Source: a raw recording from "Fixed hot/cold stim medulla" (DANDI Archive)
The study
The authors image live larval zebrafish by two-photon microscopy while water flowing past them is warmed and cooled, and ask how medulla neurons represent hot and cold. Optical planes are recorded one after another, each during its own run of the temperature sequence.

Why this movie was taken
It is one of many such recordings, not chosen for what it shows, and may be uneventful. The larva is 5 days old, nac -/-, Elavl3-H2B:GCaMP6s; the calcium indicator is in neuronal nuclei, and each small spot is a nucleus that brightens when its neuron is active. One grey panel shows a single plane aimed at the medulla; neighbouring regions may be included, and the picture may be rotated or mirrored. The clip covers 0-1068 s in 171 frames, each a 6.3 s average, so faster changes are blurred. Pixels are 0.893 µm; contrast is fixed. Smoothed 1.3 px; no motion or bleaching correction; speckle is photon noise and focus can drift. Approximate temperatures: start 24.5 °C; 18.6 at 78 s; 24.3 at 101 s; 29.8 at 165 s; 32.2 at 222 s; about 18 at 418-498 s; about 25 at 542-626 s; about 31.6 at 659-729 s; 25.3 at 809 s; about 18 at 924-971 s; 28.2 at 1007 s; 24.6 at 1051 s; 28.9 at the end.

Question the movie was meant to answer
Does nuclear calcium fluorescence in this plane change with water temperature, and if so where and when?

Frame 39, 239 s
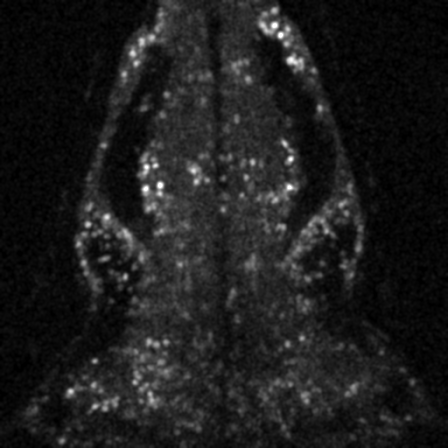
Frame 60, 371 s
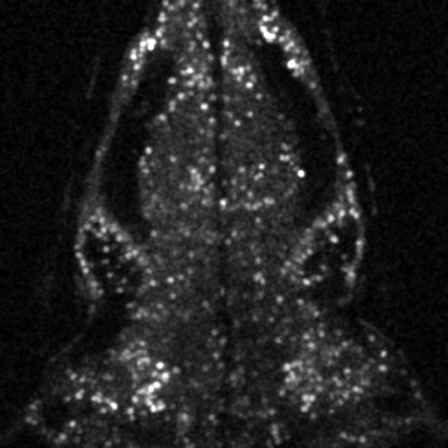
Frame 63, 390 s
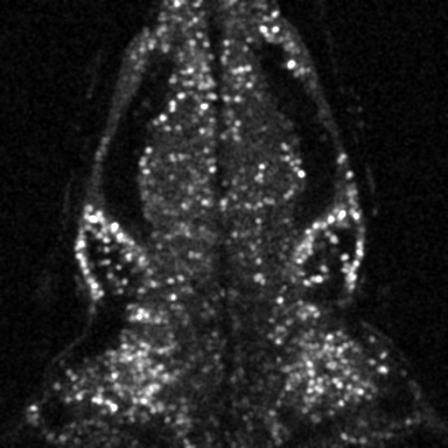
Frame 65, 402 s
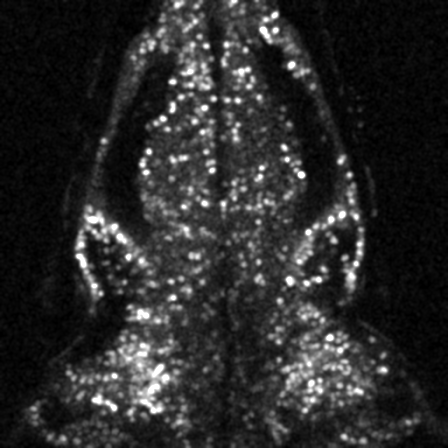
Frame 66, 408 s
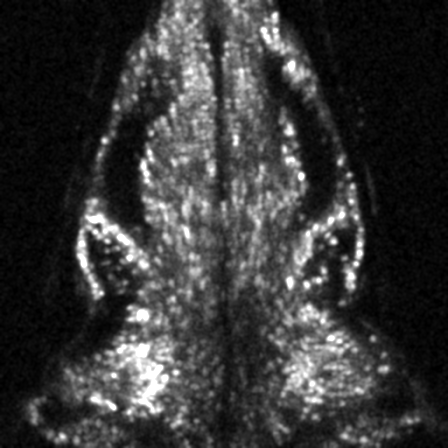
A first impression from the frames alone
Lateral-margin neurons switch on late in heat and stay bright about 70 s after the hot hold ends. Seen in frames: both margins brighten after the medial-edge heat groups (from about 226-232 s and 672-678 s). They stay bright through the hot holds and remain bright at 333-371 s and 760-792 s, when the edge groups have faded. Known: earlier notes cite a decay of 3.5-4.1 s for nuclear GCaMP6s, so leftover calcium cannot explain this. Inference: recurrent persistence of a heat signal, a lasting behavioural state after heat, or a handover to drive from falling temperature. Both sides and both cycles agree. The margins do not stay bright like this after cold.

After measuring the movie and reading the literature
Hindbrain neurons stay active well after heat ends
In one plane of one fish larva, 18 of 19 heat-responsive neurons at the two sides of the hindbrain stayed active, in both heating cycles, while the water cooled back through temperatures at which they had been nearly silent before the heat; why they do so is untested.

What is missing comes first: no recording here follows heat with a warm plateau, no other movie matches this depth, and swimming was not recorded. The pattern is well measured; its cause is untested.

The larva's hindbrain contains neurons that brighten in hot water. Two sets in this plane behave differently. The medial-edge groups turn on at 214 and 660 s, as each hot hold is reached, and are half off 13 and 38 s after the holds end. Nuclei in the thin lateral margins turn on about three frames later and are half off only 83 and 113 s after. The sequence is plain by eye.

History sets the activity. Between about 24.5 and 28.5 °C, 18 of 19 heat-responsive margin nuclei are brighter after heat than before it in both cycles, against 3 of 12 edge nuclei. Cooling at a similar rate without strong heat just before does little: mean 0.27 from 24.5 °C and 0.04 from 28.4 °C, against 3.42 and 3.27 after heat. Choosing nuclei in one cycle and testing the other gives the same split.

The first reader called this staying bright. In 11 of 19 nuclei the signal grows during cooling in both cycles; in 8 it does not. The same nuclei lose a large flash with a constant of about 13 s, slower than the reader's figure but too fast to explain the delay. At every image displacement tested the margins are bright in hold and cooling and dim before heat. Six-second averaging cannot create it.

Several measurements limit the claim. The effect is not special to the margins: 69 of 115 other heat nuclei show the history effect and 54 pass the persistence rule, although 40 of those 54 also respond to cold, as do 6 of the 19 margin nuclei. Later cooling to 18.5 °C gave a mean of 0.75. One of 19 spots may be a different cell in hold and cooling. The first offset is abrupt, with 10 of 19 nuclei dropping by over 30% in one frame while other lateral cells brighten, so cold or a change of state may end it. The cluster was seen in none of five other movies, and fish 76's margins were flat.

The best reading, an inference, is that strong heat engages these cells and subsequent cooling sustains or boosts them. A self-sustained circuit or a lasting behavioural state remains possible.

The dataset record reports no such result and its paper was not found. The nearest paper opened, PMC7729299, shows hindbrain-border activity outlasting a chemical irritant. What is left as new is the temperature history in a two-sided lateral group, in one plane of one fish.

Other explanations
1. Self-sustained persistence, perhaps with an internal clock, about 22%. For: 18 of 19 nuclei show history dependence; the left-margin ROI first drops about 80 s after cooling starts in both cycles, near 21 and 25 °C. Against: 11 of 19 rise in both cycles; per-nucleus half-offsets differ (83 and 113 s); only two cycles.
2. Lasting behavioural or arousal state after heat, about 12%. For: history dependence is widespread (69 of 115 other heat nuclei); the first offset is abrupt, 10 of 19 nuclei losing >30% between frames 62 and 63 as the left lateral ganglion-like ROI jumps 0.175 to 0.261. Against: edges in the same plane (0 of 12 persist) do not follow. No swim record, so untested.
3. Sum of a heat response and a cold response in the same cells, about 6%. For: 6 of 19 have cold responses over half their late signal. Against: 13 of 19 do not, and the late signal is already high at 24-30 °C, where cooling from 28.4 °C gave nothing.
4. Focus shift, about 3%. Matched-displacement test is against it; 17 of 19 peaks lie within 2.2 px between hold and late cooling (16 are within 1.4 px), but one differs by 5.7 px and may be a neighbour; y displacement is only a proxy for depth.
5. Indicator decay, brightness change with temperature, or thermal lag, about 2%. Against: 13 s decay, dimming edges, 13 s edge offset.

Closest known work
PMC7729299 is the nearest and the only paper opened (passages): in 5 dpf zebrafish with GCaMP6s, a region of about 20 neurons just caudal to the hindbrain-spinal cord border stayed active at least 5 min after washout of the irritant AITC, with sensitised swimming. Same: caudal hindbrain-border activity outlasting an aversive stimulus. Different: a chemical TRP agonist, no temperature change, longer time scale, other site. Left as new: a two-sided lateral strip with different activity at the same water temperature before and after heat, often rising during cooling.
PMC11041654, PMC11802458 (abstracts only): mouse brainstem and preoptic warm neurons; no such post-heat cooling signal in the abstracts.
PMC8197303 (abstract only): heat-stress calcium in ubiquitous-GCaMP zebrafish.
From memory, leads only: brain-wide zebrafish heat studies and work on hot and cold coding in the medulla; none could be retrieved.

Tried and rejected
Other planes and fish: lateral strips of planes 12 and 13 gave weak changes not specific to post-heat cooling; ROIs over fish 76's lateral margins stayed at 1.02-1.12; plane 0 and fish 72 lie at other depths. These count against generality but are not depth-matched. Rejected by test: indicator decay, displacement, thermal lag, falling temperature alone. A fixed 70-80 s clock: ROI drops agree, per-nucleus half-offsets (83 and 113 s) do not. Selection bias: the 14-nucleus set was chosen for persistence, so claims use all 19, plus a one-cycle selection tested on the other.
Processing: 6.3 s averaging blurs onset and decay by about a frame but cannot make signals lasting 80-110 s; 1.3 px smoothing and 8-bit conversion may merge neighbouring nuclei; some saturation occurs at the flash (2.4% of pixels in frame 67), so the decay constant is approximate. Frames cover the whole run (raw 1-2565 of 2576), so excerpting is not a cause.

